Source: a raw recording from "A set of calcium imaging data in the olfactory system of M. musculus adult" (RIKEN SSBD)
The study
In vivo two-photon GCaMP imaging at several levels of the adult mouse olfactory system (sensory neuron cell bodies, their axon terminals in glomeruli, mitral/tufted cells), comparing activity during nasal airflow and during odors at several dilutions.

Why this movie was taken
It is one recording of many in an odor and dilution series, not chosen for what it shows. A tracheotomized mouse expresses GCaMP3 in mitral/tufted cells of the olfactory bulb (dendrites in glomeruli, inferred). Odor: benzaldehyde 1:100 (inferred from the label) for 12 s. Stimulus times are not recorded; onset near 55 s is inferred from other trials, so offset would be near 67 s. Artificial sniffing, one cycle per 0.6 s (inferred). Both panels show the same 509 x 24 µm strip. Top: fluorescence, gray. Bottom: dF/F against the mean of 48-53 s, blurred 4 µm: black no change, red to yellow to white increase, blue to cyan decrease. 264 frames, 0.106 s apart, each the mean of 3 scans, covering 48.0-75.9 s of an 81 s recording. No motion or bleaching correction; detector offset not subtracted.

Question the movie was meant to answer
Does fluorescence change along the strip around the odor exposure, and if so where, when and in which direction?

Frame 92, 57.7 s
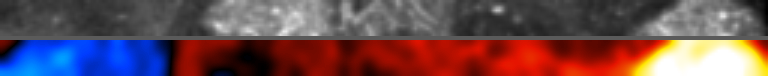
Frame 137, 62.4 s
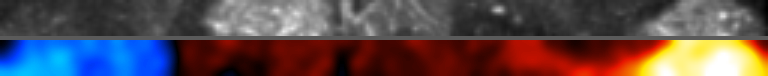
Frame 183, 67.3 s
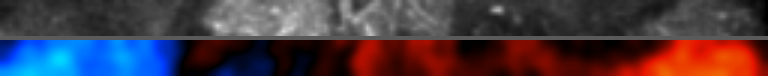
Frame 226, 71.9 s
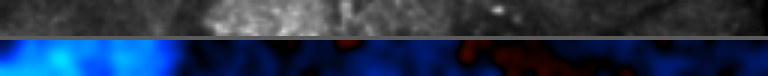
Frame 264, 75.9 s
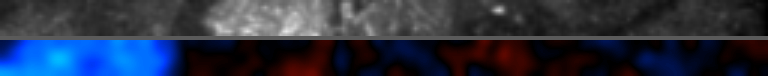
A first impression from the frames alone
A brief odor excitation flips into deep, almost rhythmless suppression that outlasts the odor and falls well below the pre-odor sniff trough. Seen: this neuropil rises at odor onset, crosses below baseline within about 0.7 s, loses its 0.6 s ripple, and is still about -32% at the end, roughly 9 s after the inferred offset. Its pre-odor troughs reached only about -13 to -15%, so the odor removes more than the sniff-modulated part. Inference: before odor these dendrites probably carried a large tonic calcium signal. Benzaldehyde then abolishes both tonic and phasic drive, through sensory neurons that are driven and then blocked or adapted, or through long-lasting glomerular inhibition. The suppression does not need the far-end glomerulus to stay active, because it persists after that tuft returns to baseline. Established: odor-evoked suppression is known in mitral/tufted cells and sensory neurons. The fast excitation followed by a multi-second silent state is the less ordinary part.

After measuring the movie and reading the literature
An odor briefly excites, then silences, one glomerulus
In one patch of mouse olfactory bulb that pulses with every sniff, strong benzaldehyde caused one short burst and then almost no pulsing for about 16 seconds, including the first 4-6 seconds after the odor, in four of four trials of that same patch; the cause was not tested.

Untested first: nothing offered can separate mechanisms. There is no blank trial, dilution series, sensory-terminal movie or blocker, and all four movies are one field with one odor.

Dendrites of mitral/tufted cells in glomeruli pulse with airflow even without odor. The left patch of this strip does so strongly, with a 14.5% ripple and troughs to -16%. At the inferred odor onset it brightens once, to +50%, then falls; it crosses baseline 0.5 s after the peak and leaves its pre-odor range by 0.85 s. It settles near -36% during odor and -39% after. The ripple falls to about 3% of its former size during odor, still above the null, and then into the null. G2, in the same frames, keeps pulsing, so airflow, focus and the measure did not fail. The sequence occurs in 4 of 4 trials and 8 of 8 trial-regions, confined to one block of columns. Three-scan averaging, blur and display scaling cannot produce it; the gray panel shows it too.

Two corrections to the first reading. Recovery begins within the movie: the mean leaves its minimum at 71.2-73.2 s and a 1.2-2.2% ripple is back by 73.5-76 s in 8 of 8. So near-silence lasts about 16 s, 4-6 s beyond odor, though the mean is still -32% at the end. And the gap between trough and floor does not show tonic drive: short phasic bursts through the measured decay predict as much ripple or more in 8 of 8, though a wider drive or some tonic drive fits as well.

Best explanation, about 50%: the first odor sniff strongly drives this patch's sensory neurons, which then fall silent or adapt. OMP-lacking receptor neurons do this, but OMP-intact ones in that study did not. Circuit inhibition is close behind, about 35%. It gains from a finding against me: G2 and G3 also dip after odor and keep only 0.62-0.72 and 0.23-0.30 of their ripple. It loses a little because the floor stays flat once the right-hand glomerulus is near baseline.

The nearest opened paper, PMC8059884, reports biphasic glutamate input in 3.5% of glomerulus-odor pairs and suppressed M/T calcium matched by lower glutamate. What is left is degree: near-loss of a large air-driven rhythm after one odor sniff, outlasting the odor. The probable source, Iwata et al. 2017, and two close papers could not be opened, so this may already be plotted. Verdict: a confirmed, clean case of a known kind, mechanism open. Imaging sensory terminals here over the dilutions would decide.

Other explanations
1) Presynaptic, intraglomerular or lateral inhibition, about 35%. For: immediate at onset; suppression grows with overall excitation in M/T glomeruli; G2 and G3 share a post-odor dip. Against: the floor stays flat at 68-72 s when the right-hand glomerulus is near +4 to +7%. That opposes only fast inhibition from that one neighbour; slow GABA-B or unseen glomeruli remain.
2) Receptor-level inhibition (inverse agonism or antagonism), about 10%. For: odor inhibition at the receptor is discussed and antagonism shown in vivo. Against: does not alone predict the initial peak.
3) Dimming, bleaching, drift or hemodynamics, under 5%. Against: borders are sharp, neighbours brighten, rhythm is lost and returns.
4) GCaMP3 buffering or slow decay, under 5% as the cause; it affects the pre-odor trough and the fall, not a 16 s loss.

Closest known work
Nearest opened paper: PMC8059884. Glutamate input to M/T dendrites was biphasic (excited and suppressed) in 3.5% of glomerulus-odor pairs, purely suppressed in 7.2%, and suppressed M/T calcium was mostly matched by lower glutamate. Same: kind of event and the input-loss reading. Left as new, at most: near-complete loss of a large air-driven rhythm after one odor sniff, outlasting a 12 s odor by 4-6 s, in one patch; not found in the passages read.
PMC7198493 (opened): receptor neurons without OMP fire briefly, are suppressed for seconds and recover; OMP-intact ones are not silenced.
PMC11908152 (opened): awake M/T glomeruli, benzaldehyde included, suppression growing with concentration; its non-monotonic drop is stated not to be rapid adaptation.
PMC7378796 (opened): sniff-locking of sensory and M/T cells, no odor abolition of it in the passages read.
PMC6597857 (opened): inhalation-linked suppression is rare in M/T cells. PMC5890244 (opened): sister M/T cells excited or inhibited. PMC7335155 (opened): receptor antagonism. PMC3610170 and PMC4672005, opened: M/T habituation. PMC13116878 (opened): airflow contributes to basal glomerular activity.
PMC4585128 (abstract only): habituation from reduced peripheral input.
Not open, and could already contain this: Lecoq 2009 PMC6666444, Patterson 2013 PMC3761593.

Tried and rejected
Could the processing produce it? Three-scan averaging (0.106 s) cannot remove a 0.6 s rhythm, and neighbours keep theirs. dF/F scaling cannot: the gray panel shows the same loss. The 4 um blur can mix edges, and the strip is one optical plane, so small residuals are unsafe. The excerpt ends at 75.9 s, so full recovery is not seen. The unsubtracted offset makes percentages underestimates, but scales ripple and fall alike.
Gray-panel falls (about -50%) were not used, as fixed contrast clips low values.
AGAINST MY READING: odor ripple is above null in 8 of 8, so not fully silent; L2 keeps about 6-8% of its ripple and up to 23% survives in single column bins, with a changed phase relation to G2, perhaps stray light. G2 and G3 dip after odor too. All-phasic short bursts overpredict ripple in most trace fits, up to twofold in FOV2_10, so some tonic drive is possible. The 3-5% extra step at offset is shared with the dark gap.

